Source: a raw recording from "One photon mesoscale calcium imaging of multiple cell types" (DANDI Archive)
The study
The collection holds one-photon widefield recordings of the dorsal cortex of mice with GCaMP6 in excitatory neurons (imaged awake and anaesthetized) or in PV, SOM or VIP interneurons (awake), so that cortex-wide activity can be compared across brain states and cell types.

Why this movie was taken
It is one of the anaesthetized recordings of excitatory neurons; the same mouse was also filmed awake. No stimulus or behaviour is recorded, and the clip was not chosen for its content. Both hemispheres are seen from above, front at the top. Left: raw fluorescence at 470 nm excitation, vessels dark. Right: 470 nm dF/F minus 395 nm (reference) dF/F, each against the pixel's median in this clip, from -1.8% (black) to +2.5% (white); brighter means more calcium. The signal is pooled; single cells are not resolved. Vessel-shaped changes and flicker outside the brain are residual blood or movement signals. Each wavelength was taken at 10 Hz; three raw frames are averaged per movie frame (0.3 s), 200 frames, 0 to 59.7 s. The right panel is smoothed, with dim and saturated pixels damped; motion and bleaching are uncorrected. Spatial scale is not reliably recorded.

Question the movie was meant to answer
How does pooled excitatory-neuron calcium vary over time and across the two hemispheres under anaesthesia, if it varies at all?

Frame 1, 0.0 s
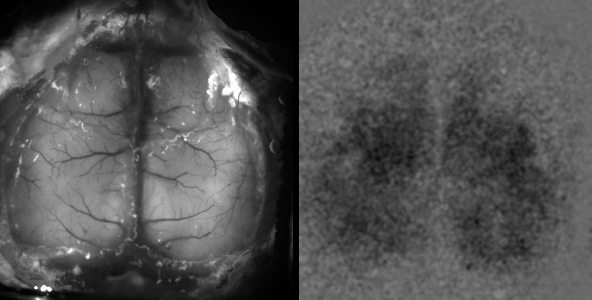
The excitatory neurons of both cortical hemispheres carry less calcium than is typical for this clip, which may mean little synchronized firing just now. Pooled GCaMP6 signal lies about 0.7% below its clip median across both sides and about 1% below it in central cortex, probably including somatosensory areas. The dips are roughly mirrored but patchy. The frontmost cortex and the midline, where the sagittal sinus covers the tissue, stay nearer the median.

These neurons excite one another locally, send axons across the corpus callosum to the opposite hemisphere, and exchange signals with the thalamus; interneurons restrain them. Spikes open voltage-gated calcium channels, and GCaMP6 brightens as it binds the calcium, so each pixel sums many cell bodies, dendrites and axons and lags spiking. In other anaesthetized preparations, cortical populations often alternate between depolarized, firing "up" states and hyperpolarized, quiet "down" states, which can spread as waves or appear on both sides together. This unstimulated recording asks whether such spontaneous variation occurs here and how far the hemispheres share it.

This frame could be a down state, but a single time point does not show silence. Each pixel is compared with its own median over the whole minute, so slow drift from bleaching or blood could also place an opening frame low, although the broad dips do not follow the dark vessels.

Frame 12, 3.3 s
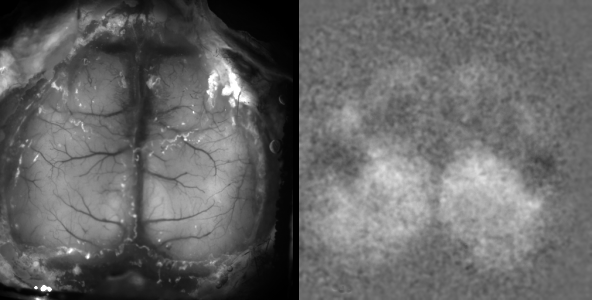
The excitatory neurons are switching between low- and high-calcium phases within about half a second, which supports the up/down-state reading of the opening frame. The initial low phase deepened in central cortex, then a left lateral population, probably somatosensory, became active at 0.9 s, about one 0.3 s step before its right counterpart; by 1.2 s both fired strongly. By 1.8 s calcium was low again across most of central and posterior cortex, suggesting a brief burst followed by quiet.

A second episode began in anterolateral patches and weakly in posterior midline cortex (probably retrosplenial), intensified at both lateral sites by 2.4 s, and moved to mirrored anterolateral cortex by 3.0 s. Now posterior and medial cortex is broadly active on both sides, while lateral sites are at or below their median. Activity may have spread from lateral to posteromedial cortex, or separate areas may have fired in turn.

Callosal axons or shared thalamic drive could align the hemispheres, though imperfectly. Blood-volume changes are usually slower than these swings.

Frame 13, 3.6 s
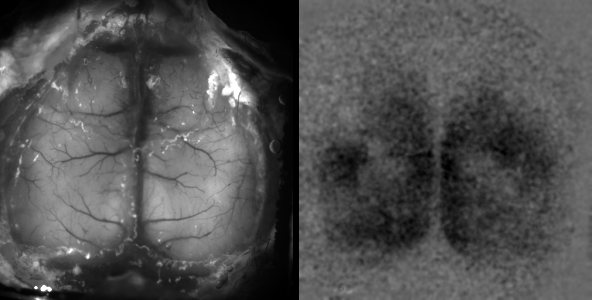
The excitatory neurons have dropped out of the posterior active phase almost together in both hemispheres. Within one 0.3 s step, GCaMP6 signal falls from well above to below its median across posterior and medial cortex, and the low phase reaches forward into central, probably motor, areas. Such a fall needs firing to stop or drop sharply across the population, so that calcium is pumped out and leaves the indicator.

The decline is uneven. Lateral sites, already low while posterior cortex was active, are now among the lowest, along with cortex beside the midline and at the back. A mirrored patch between them, within the previously brightest region, stays nearer its median, probably because its calcium is still clearing or its neurons stopped later.

In other slow-wave preparations, potassium currents, synaptic fatigue and inhibition help end up states, and quiet can begin more synchronously than firing. Shared thalamic or callosal input could align this shutdown, but calcium alone cannot identify the cause.

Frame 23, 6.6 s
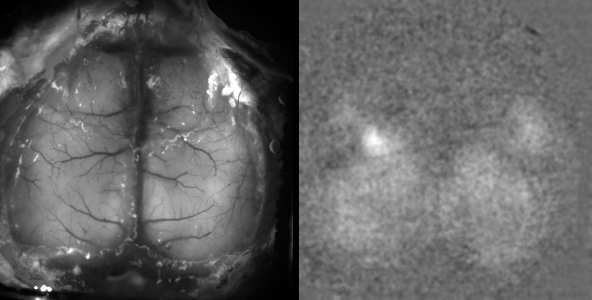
The excitatory neurons stay mostly in a low-calcium phase for over two seconds, while small populations fire within it, then re-enter a broad active phase. By 4.2 s paired foci appear in posterior midline cortex, probably retrosplenial, with another in left anterolateral cortex. At 4.8 s compact lateral populations, probably somatosensory, fire strongly in both hemispheres, yet central cortex stays deeply low and no broad phase follows. At 5.7 s the left lateral site fires again, now without a comparable partner on the right. These look like local up states, so callosal coupling does not force the hemispheres to fire together.

At 6.3 s lateral foci light up on both sides, this time stronger on the right, and by 6.6 s medial and posterior cortex is active bilaterally, with a bright left focus just medial to the earlier one and a weaker patch on the right. Recurrent excitation, or shared thalamic drive, probably recruited this wider population as it recovered. A mirrored lateral burst therefore precedes this broad phase but is not sufficient for one, and the changing dominance argues against one fixed starting site.

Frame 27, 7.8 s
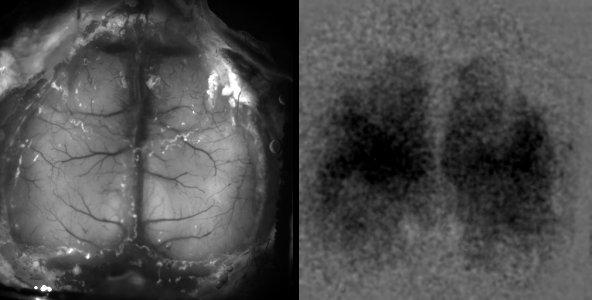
The excitatory neurons end the broad active phase quickly, then fall in a second step into the deepest shared low-calcium phase of these notes. By 6.9 s calcium has dropped across posterior and medial cortex, below its median and lowest at the posterior midline, probably retrosplenial, while central cortex is only back at its median and the left focus fades more slowly. The paired midline populations briefly brighten at 7.2 s and weaken by 7.5 s, so local firing probably continued within the decline.

Between 7.5 and 7.8 s the signal drops sharply in both hemispheres, from frontal to posterior cortex. Residual firing probably stopped almost everywhere together, a more complete down state than before, with posterior midline cortex least affected in this second step. The lowest areas include both lateral sites that were bright at 6.6 s. Activity-dependent potassium currents or synaptic fatigue could deepen quiet there, but posterior cortex was also active and falls less. Blood following activity could add to the dip, though this last step is fast for blood alone.

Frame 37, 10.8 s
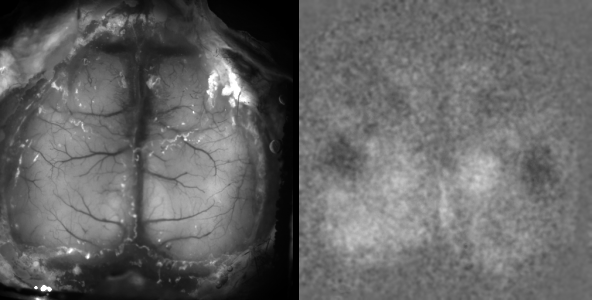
The excitatory neurons leave the deep quiet phase from the side, with lateral populations firing before medial and posterior cortex. Central calcium stays very low through 8.4 s, then at 8.7 s compact, mirrored foci, probably somatosensory, light up in both hemispheres while their surroundings remain low. They fade by 9.3 s, when weaker patches appear in left anterolateral and posterior cortex.

A second lateral burst follows. The left focus is strongest at 9.9 s, with posterior midline cortex among the lowest areas; by 10.2 s the left is fading and the right has become the brighter. Callosal axons conduct within tens of milliseconds, so this lag probably reflects slow local recruitment or separate triggering.

Now both lateral sites are below their median while medial and posterior cortex is moderately active, more widely on the left. This repeats the lateral-to-posteromedial order seen by 3.3 s, favouring a recurring sequence. Fatigue or potassium currents could silence the early sites, but a travelling wave is not resolved.

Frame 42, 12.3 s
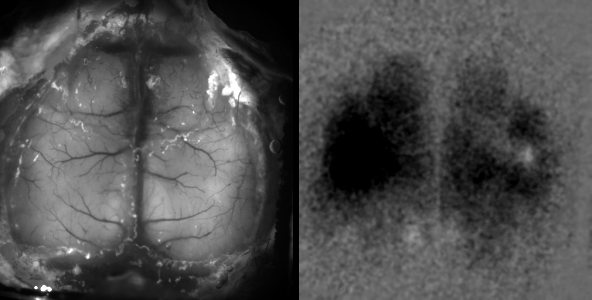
The excitatory neurons end the active phase from the posterior midline outward, then sink in two steps into a deep but lopsided quiet phase. At 11.1 s paired strips beside the posterior midline, probably retrosplenial, are already low while neighbouring medial cortex is still modestly active. By 11.4 s calcium is low across both hemispheres. Retrosplenial cortex was also the lowest medial area when the earlier broad phase ended at 6.9 s, so its early exit may be a regular feature; its sparing at 7.8 s came in a second, later step.

Calcium partly recovers at 11.7 s, suggesting weak, scattered firing, then falls again. By 12.3 s left lateral and central cortex is much lower than the right. Stronger potassium currents or less input could deepen quiet there; blood following the 9.9 s left burst may add, but the dip and rebound are too quick for blood alone.

Within the right's quiet, a small lateral population, probably somatosensory, begins firing, faintly at 12.0 s and clearly now. Its left counterpart stays low, so a local up state can again start without its partner.

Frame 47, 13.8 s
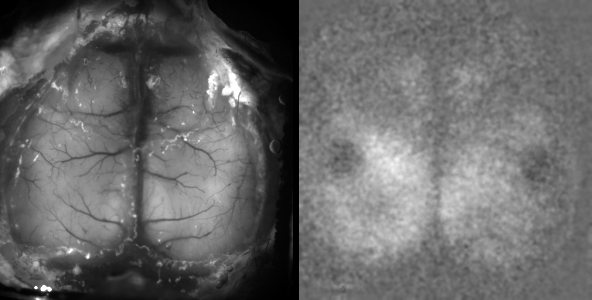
The excitatory neurons climb out of the quiet phase through a relay of local bursts that ends in a broad active phase on both sides. At 12.6 s only a left posterolateral population, probably visual, clearly brightens, while the small right focus weakens. By 12.9 s calcium is back near its median over most of cortex, both lateral sites fire (the right far more strongly), and paired posterior midline populations, probably retrosplenial, join. These outlast the lateral burst at 13.2 s, then fade as mirrored foci light up at 13.5 s just medial to the earlier lateral sites.

Now posterior and medial cortex is active in both hemispheres, strongest in left central cortex, while the lateral sites are low again. The intermediate foci strengthen the case for lateral-to-medial spread, probably through local recurrent excitation, with fatigue quieting cells behind it. Retrosplenial cortex firing before them suggests a second, separate starting site. Callosal or thalamic input could pair the hemispheres despite the unequal start.

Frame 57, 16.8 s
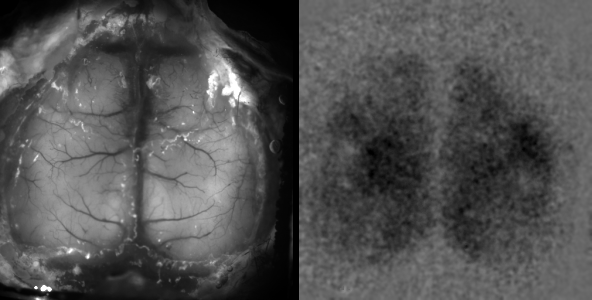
The excitatory neurons end the broad active phase at the posterior midline first, then retrosplenial cortex (probable identity) fires again on both sides while the rest is quiet. At 14.1 s the paired strips have plunged to about 1.7% below their median, from 1.2% above it one 0.3 s step earlier, while central cortex is still near or slightly above its median. By 14.4 s the pattern is reversed: the strips are active and calcium is low across central and lateral cortex, except for a small left lateral focus that is gone by 14.7 s. So abrupt a rebound argues against lasting fatigue in the strips; brief inhibition or lost input fits better.

The pair dims slightly, then strengthens by 15.3 s. Anterolateral strips are now active too, more strongly on the left, with quiet cortex between them and the midline. Long-range corticocortical axons or shared thalamic input could recruit such separated areas together; this supports retrosplenial cortex as a separate starting site.

By 15.9 s calcium is near its median almost everywhere. Mirrored lateral and small frontal foci brighten at 16.2 s, but by 16.8 s both hemispheres share a deep quiet phase, probably a widespread down state. No broad medial phase is seen after this lateral burst, so lateral-to-medial spread is probably not obligatory, though a very brief one could be missed.

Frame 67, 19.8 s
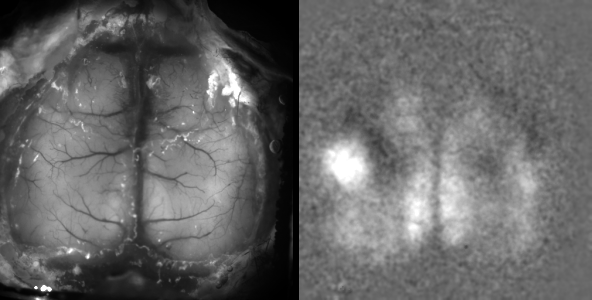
The excitatory neurons leave the deep quiet phase by the lateral-to-medial sequence again, fall into a second deep quiet phase, then build an episode in which lateral and retrosplenial (probable identity) populations are active together. At 17.1 s the left lateral site fires intensely against a weaker right one, at 17.4 s both are active, and by 17.7 s they have faded while central and posterior cortex is active on both sides. This repeat strengthens the case for a favoured order, though at 0.3 s per frame spread and successive triggering look alike. The retrosplenial strips drop first, at 18.0 s, while central cortex is still active, and by 18.6 s calcium is deeply low almost everywhere.

At 18.9 s far-lateral foci, stronger on the right, flank quiet central cortex, with faint frontal and posterior midline pairs. Now a left lateral population fires intensely against a weaker right strip, so dominance switches sides. The retrosplenial strips are nearly matched, suggesting tighter callosal coupling or shared thalamic drive there. Cortex just medial to the left focus stays low, as it was before the burst, so it is probably still unrecruited rather than newly inhibited.

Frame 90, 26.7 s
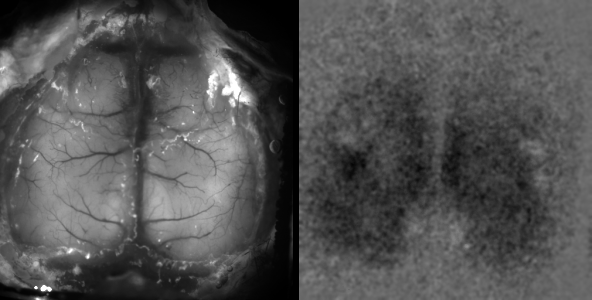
The excitatory neurons pass through two strong bilateral active phases, with lateral, retrosplenial and anterolateral populations (probable identities) taking turns between them, then fall into another deep quiet phase. At 20.1 s, one step after the intense left lateral burst, central, medial and posterior cortex is active almost equally on both sides, including the tissue medial to that focus that had been low; this fits the idea that it was unrecruited. The retrosplenial strips are below their median by 20.4 s while central cortex is still active.

At 21.9 s most central and posterior cortex is low, while anterolateral strips are weakly active, more so on the left. By 23.4 s these sites are low on both sides, probably from post-burst potassium currents, and paired lateral, posterolateral and retrosplenial foci fire. The stronger lateral focus is on the right here but on the left at 24.3 s, so dominance still switches.

At 25.5 s mirrored arcs run from frontal to lateral cortex, and by 25.8 s central and posterior cortex is broadly active, the lateral-to-medial order again. The retrosplenial strips fall first, far below their median at 26.4 s, and have already begun to recover by 26.7 s as calcium elsewhere sinks. The posterior midline thus looks spared because its neurons stopped earlier, not later.

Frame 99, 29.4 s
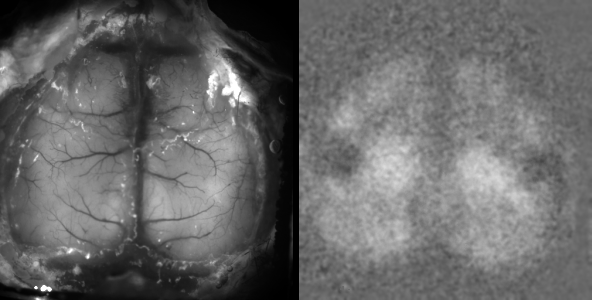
The excitatory neurons leave the deep quiet phase through a strong, nearly matched lateral burst, fall briefly quiet, then run through the lateral-to-medial sequence into a broad active phase. Calcium is back near its median by 27.6 s. At 28.2 s both lateral sites, probably somatosensory, fire intensely with weaker paired frontal foci, so these areas were probably recruited together through callosal, corticocortical or shared thalamic input. The lateral foci persist at 28.5 s, the left extending medially, as expected if recurrent excitation recruits neighbouring cells.

By 28.8 s both foci have collapsed and calcium is low across much of cortex, with the retrosplenial strips among the lowest. At 29.1 s anterolateral arcs light up on both sides, stronger on the left, and by 29.4 s medial, posterior and frontal populations are active while the lateral sites are slightly below their median. The first lateral burst therefore failed to bring on a broad phase within 0.6 s, whereas the second, farther forward, was followed by one within 0.3 s. Potassium currents or synaptic fatigue left by the first burst may explain the quiet between them, though the two bursts may simply have had different triggers.

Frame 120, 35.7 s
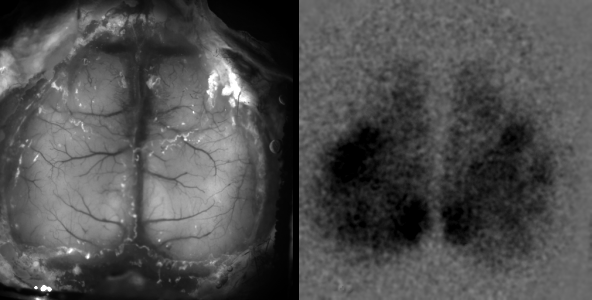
The excitatory neurons alternate between retrosplenial (probable identity) and more lateral populations, then fall into another deep quiet phase shared by both hemispheres. The broad phase ends by 29.7 s, lowest in the retrosplenial strips and at the left lateral site. At 30.6 s the paired strips fire while lateral and central cortex is low. By 31.5 s this has reversed, with central and medial populations active on both sides and the strips near their median. The strips burst again at 32.7 s, and paired lateral foci follow at 33.0 s, stronger on the right.

The strips are low at 33.6 s, when a long frontal-to-posterolateral arc fires on the right against weaker patches on the left; one step later the left arc is the stronger. They stay at or below their median through the broad central and posterior phase at 34.5 s. This supports retrosplenial cortex following partly its own up/down timing, perhaps set by separate thalamic or corticocortical input. Its right strip is much stronger at 30.6 s, yet both strips rise and fall in the same frames.

At 35.1 s the strips fire alone, returning to their median by 35.4 s. At 35.7 s calcium is low almost everywhere, lowest in left lateral cortex and both retrosplenial areas. Fatigue after that burst could explain their depth, with shared loss of input an alternative.

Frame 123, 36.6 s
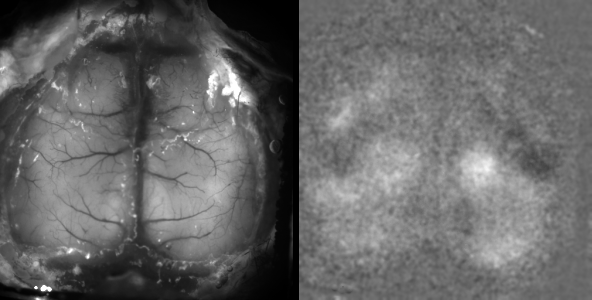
The excitatory neurons leave the deep quiet phase by the lateral-to-medial sequence, this time within 0.9 s and with no widespread quiet between its stages. At 36.0 s a right anterolateral-to-lateral arc fires while central cortex stays low on both sides and its left counterpart brightens only faintly. By 36.3 s mirrored arcs are active, so the right led by about one frame. Callosal axons could have recruited the left, though slower local build-up under shared thalamic drive would look alike.

Now the arcs have mostly faded, and central and posterior populations, probably parietal and visual, are active: a compact focus plus a posterior patch on the right, broader and weaker on the left. This supports linked stages, as arcs did just before the 29.4 s phase. Yet cortex just medial to the right arc, low while the arc fired, only regains its median as the focus beyond it brightens, so activity may jump through long-range axons rather than cross every neighbour. The right lateral site itself is now below its median. Retrosplenial cortex (probable identity) recovers from its deep low without an obvious burst.

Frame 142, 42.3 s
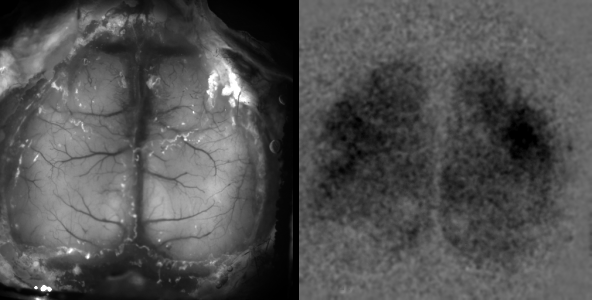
The excitatory neurons of retrosplenial cortex (probable identity) stay largely out of the activity elsewhere until they join the strongest bilateral active phase so far, before both hemispheres sink into a shared deep quiet phase. At 37.2 s lateral, central and posterior cortex is broadly active while the paired strips are only near their median; at 37.5 s they drop very low with a left central focus still firing. They are low again at 38.4 s, when the lateral sites are low too.

Mirrored arcs from frontal to lateral cortex, probably somatosensory and motor, fire at 38.7 and 39.3 s and intensely at 39.6 s, with the strips weakly active by then. At 40.5 s lateral activity has shifted backward, more strongly on the left, while the strips are low again. No retrosplenial burst is visible before these dips, which favours lost input or active inhibition over post-burst fatigue, though a brief burst could be missed.

The arcs fire once more at 40.8 s, and at 41.1 s central, medial and posterior cortex, now including the strips, is active on both sides, repeating the lateral-to-medial order. By 41.4 s the strips have fallen below their median while central bands remain active. By 42.3 s calcium is low almost everywhere, deepest at a right anterolateral site that had burst about as strongly as its partner, so burst size alone does not set the depth of quiet. Left posterolateral cortex, probably visual, is least affected.

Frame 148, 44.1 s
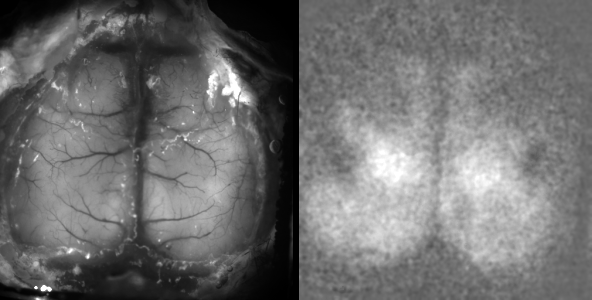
The excitatory neurons climb out of the deep quiet phase through nearly the same relay as at 12.6 to 13.8 s, ending in a broad active phase on both sides. At 42.6 s most cortex is back near its median, but mirrored anterolateral bands stay low and a right population just behind them fires; its left partner follows at 42.9 s. At 43.2 s smaller lateral and posterolateral (probably visual) foci remain, then the retrosplenial strips (probable identity) burst together at 43.5 s and are back near median by 43.8 s.

Mirrored foci then light up just medial to the low lateral sites, and by 44.1 s central and posterior cortex is active bilaterally. Retrosplenial firing again comes just before these foci, so the "separate starting site" reading at 13.8 s needs softening: it may be a linked step, perhaps through corticocortical or thalamic input. The lateral sites, far below their median at 43.8 s, only regain it as their surroundings become strongly active, as expected if post-burst fatigue or potassium currents outlast their firing.

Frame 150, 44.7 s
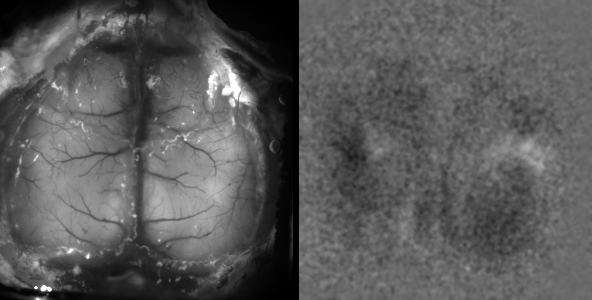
The excitatory neurons end the broad active phase from the posterior midline outward, while the right lateral population starts firing again. By 44.4 s the paired retrosplenial strips (probable identity) have fallen well below their median, but the central foci beside them are still fading and posterior cortex is near or slightly above its median. This repeats the midline-first shutdown at 11.1, 14.1, 26.4 and 41.4 s. The strips' earlier burst at 43.5 s makes fatigue or potassium currents plausible here, though lost input would look alike.

By 44.7 s calcium is low in right posterior cortex, probably visual, and in left lateral cortex, while the strips have partly recovered. The right lateral site, only back at its median at 44.1 s, brightens by 44.4 s and now forms an arc against only a faint left central remnant. Any post-burst suppression there was therefore brief, so the hemispheres probably recover excitability at different times, or the right received stronger input.

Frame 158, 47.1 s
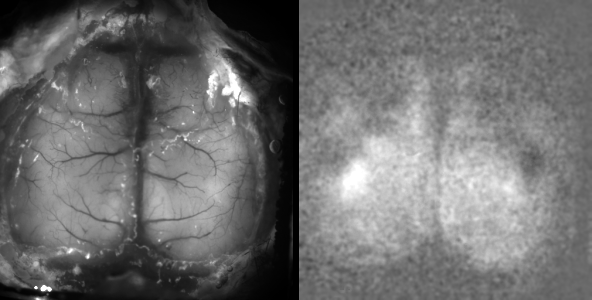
The excitatory neurons pass through local bursts before entering a broad active phase in both hemispheres. The retrosplenial strips (probable identity) fire at 45.0 s, more strongly on the left, within 0.6 s of their 44.4 s low, so any fatigue there was brief and lost input gains support. By 45.6 s they are quiet and small lateral foci fire amid low calcium, so a retrosplenial burst does not by itself trigger a broad phase.

By 46.8 s a left lateral population, probably somatosensory, fires intensely just behind and medial to the 45.6 s focus, in tissue that had been low. Rested neurons there were probably more excitable. The matching right side has only weak activity, yet both retrosplenial strips fire, and by 47.1 s medial and posterior cortex is active almost equally in both hemispheres. Shared thalamic or callosal drive could equalize this stage. The left focus remains bright, unlike the usual low lateral sites, through continued firing or slow calcium clearance.

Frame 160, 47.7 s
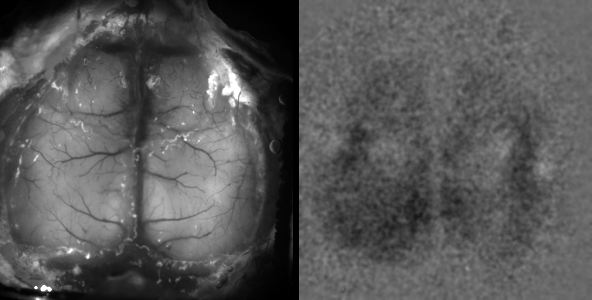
The excitatory neurons shut down the broad active phase within 0.6 s, again starting near the posterior midline, and enter a quiet phase shared by both hemispheres. By 47.4 s calcium in retrosplenial cortex (probable identity) has fallen by about 1%, roughly twice the fall in central cortex, to slightly above its median; left posteromedial cortex is low too, while left central and right posterior populations stay moderately active. Retrosplenial cortex has led or exceeded the fall at most broad endings since 6.9 s, so early exit there looks like a regular order; stronger local inhibition or early loss of thalamic input could produce it.

The intense left lateral focus fades in that step as the left peak moves to the weaker anteromedial focus already present at 47.1 s, fitting lateral-to-medial progression. A right far-lateral population fires briefly as well, beside tissue that had been low.

By 47.7 s calcium is lowest beside the posterior midline, in left posterior cortex and along a right lateral strip. Mirrored central patches are less depressed, probably because their neurons stopped later or their calcium is still clearing.

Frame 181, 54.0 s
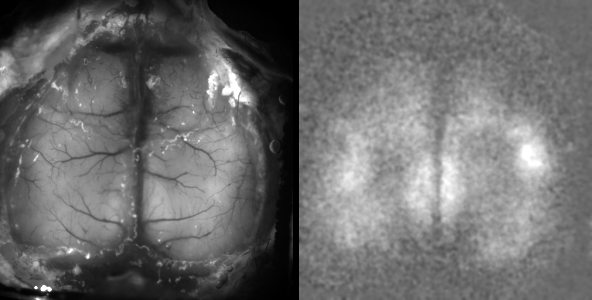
The excitatory neurons of retrosplenial cortex (probable identity) fire three times while lateral cortex is quiet, then join lateral populations in a shared active phase. From 48.3 to 48.9 s and at 51.0 and 53.1 s the paired strips are active, with the right somewhat stronger. Both lateral sites are low, and at 51.0 and 53.1 s they are deeply low, so a down state can be regional and nearly mirrored.

Within about a second of the first two, central and posterior cortex is active on both sides, with an intense left focus at 49.8 s and a right-dominant one at 51.9 s. Anterolateral activity comes between: on both sides at 49.5 s, mainly on the left at 51.3 s. Retrosplenial firing may help recruit these populations through corticocortical axons, though 45.6 s shows it is not sufficient. The strips are the area that falls low first, at 50.4 and 52.2 s, with central cortex still active. At 52.8 s right lateral foci fire while the strips are low.

By 54.0 s lateral, posterior (probably visual) and retrosplenial populations form a ring around less active central cortex, so the alternation is not strict mutual suppression. The active midline pair now lies farther forward, suggesting retrosplenial cortex contains subregions recruited separately, perhaps by different thalamic inputs.

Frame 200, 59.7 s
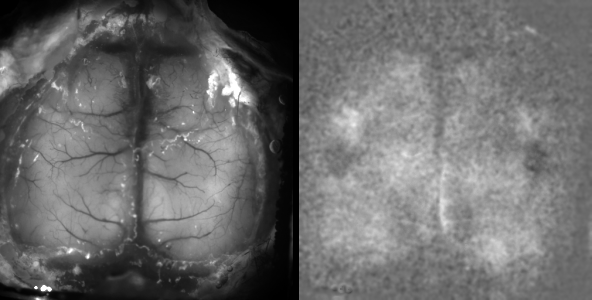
The excitatory neurons run through two more strong broad active phases, and the recording ends as a third develops. At 54.3 s the retrosplenial pair (probable identity) fires more strongly than at any earlier time while central and posterior cortex fills the ring's less active centre. By 54.9 s the pair has faded, a left anterolateral-to-central band fires intensely and central and posterior cortex is active on the right, so here retrosplenial firing peaked before central cortex. The strips are active again at 55.5 s. At 55.8 s left lateral and posterior cortex is low while a right lateral focus and the midline stay modestly active, so the hemispheres can shut down unequally.

Lateral foci fire on both sides at 56.4 s and intensely on the left at 57.3 s, before bilateral activity at 57.9 s. The strips fall below their median first, at 58.2 s, fire again at 58.5 and 59.1 s, and anterolateral arcs at 59.4 s lead into moderate posterior and medial activity at 59.7 s, with the lateral sites nearer their median. The thin midline line is probably vessel movement, not retrosplenial firing.

Overall, pooled calcium varies strongly in up/down-like episodes, shared by the hemispheres but not locked in strength or starting site. The signal also rose slowly through the minute, which could be calcium, blood or bleaching. Shared thalamic and callosal input on locally excitable cortex would explain the sharing, but is untested here.

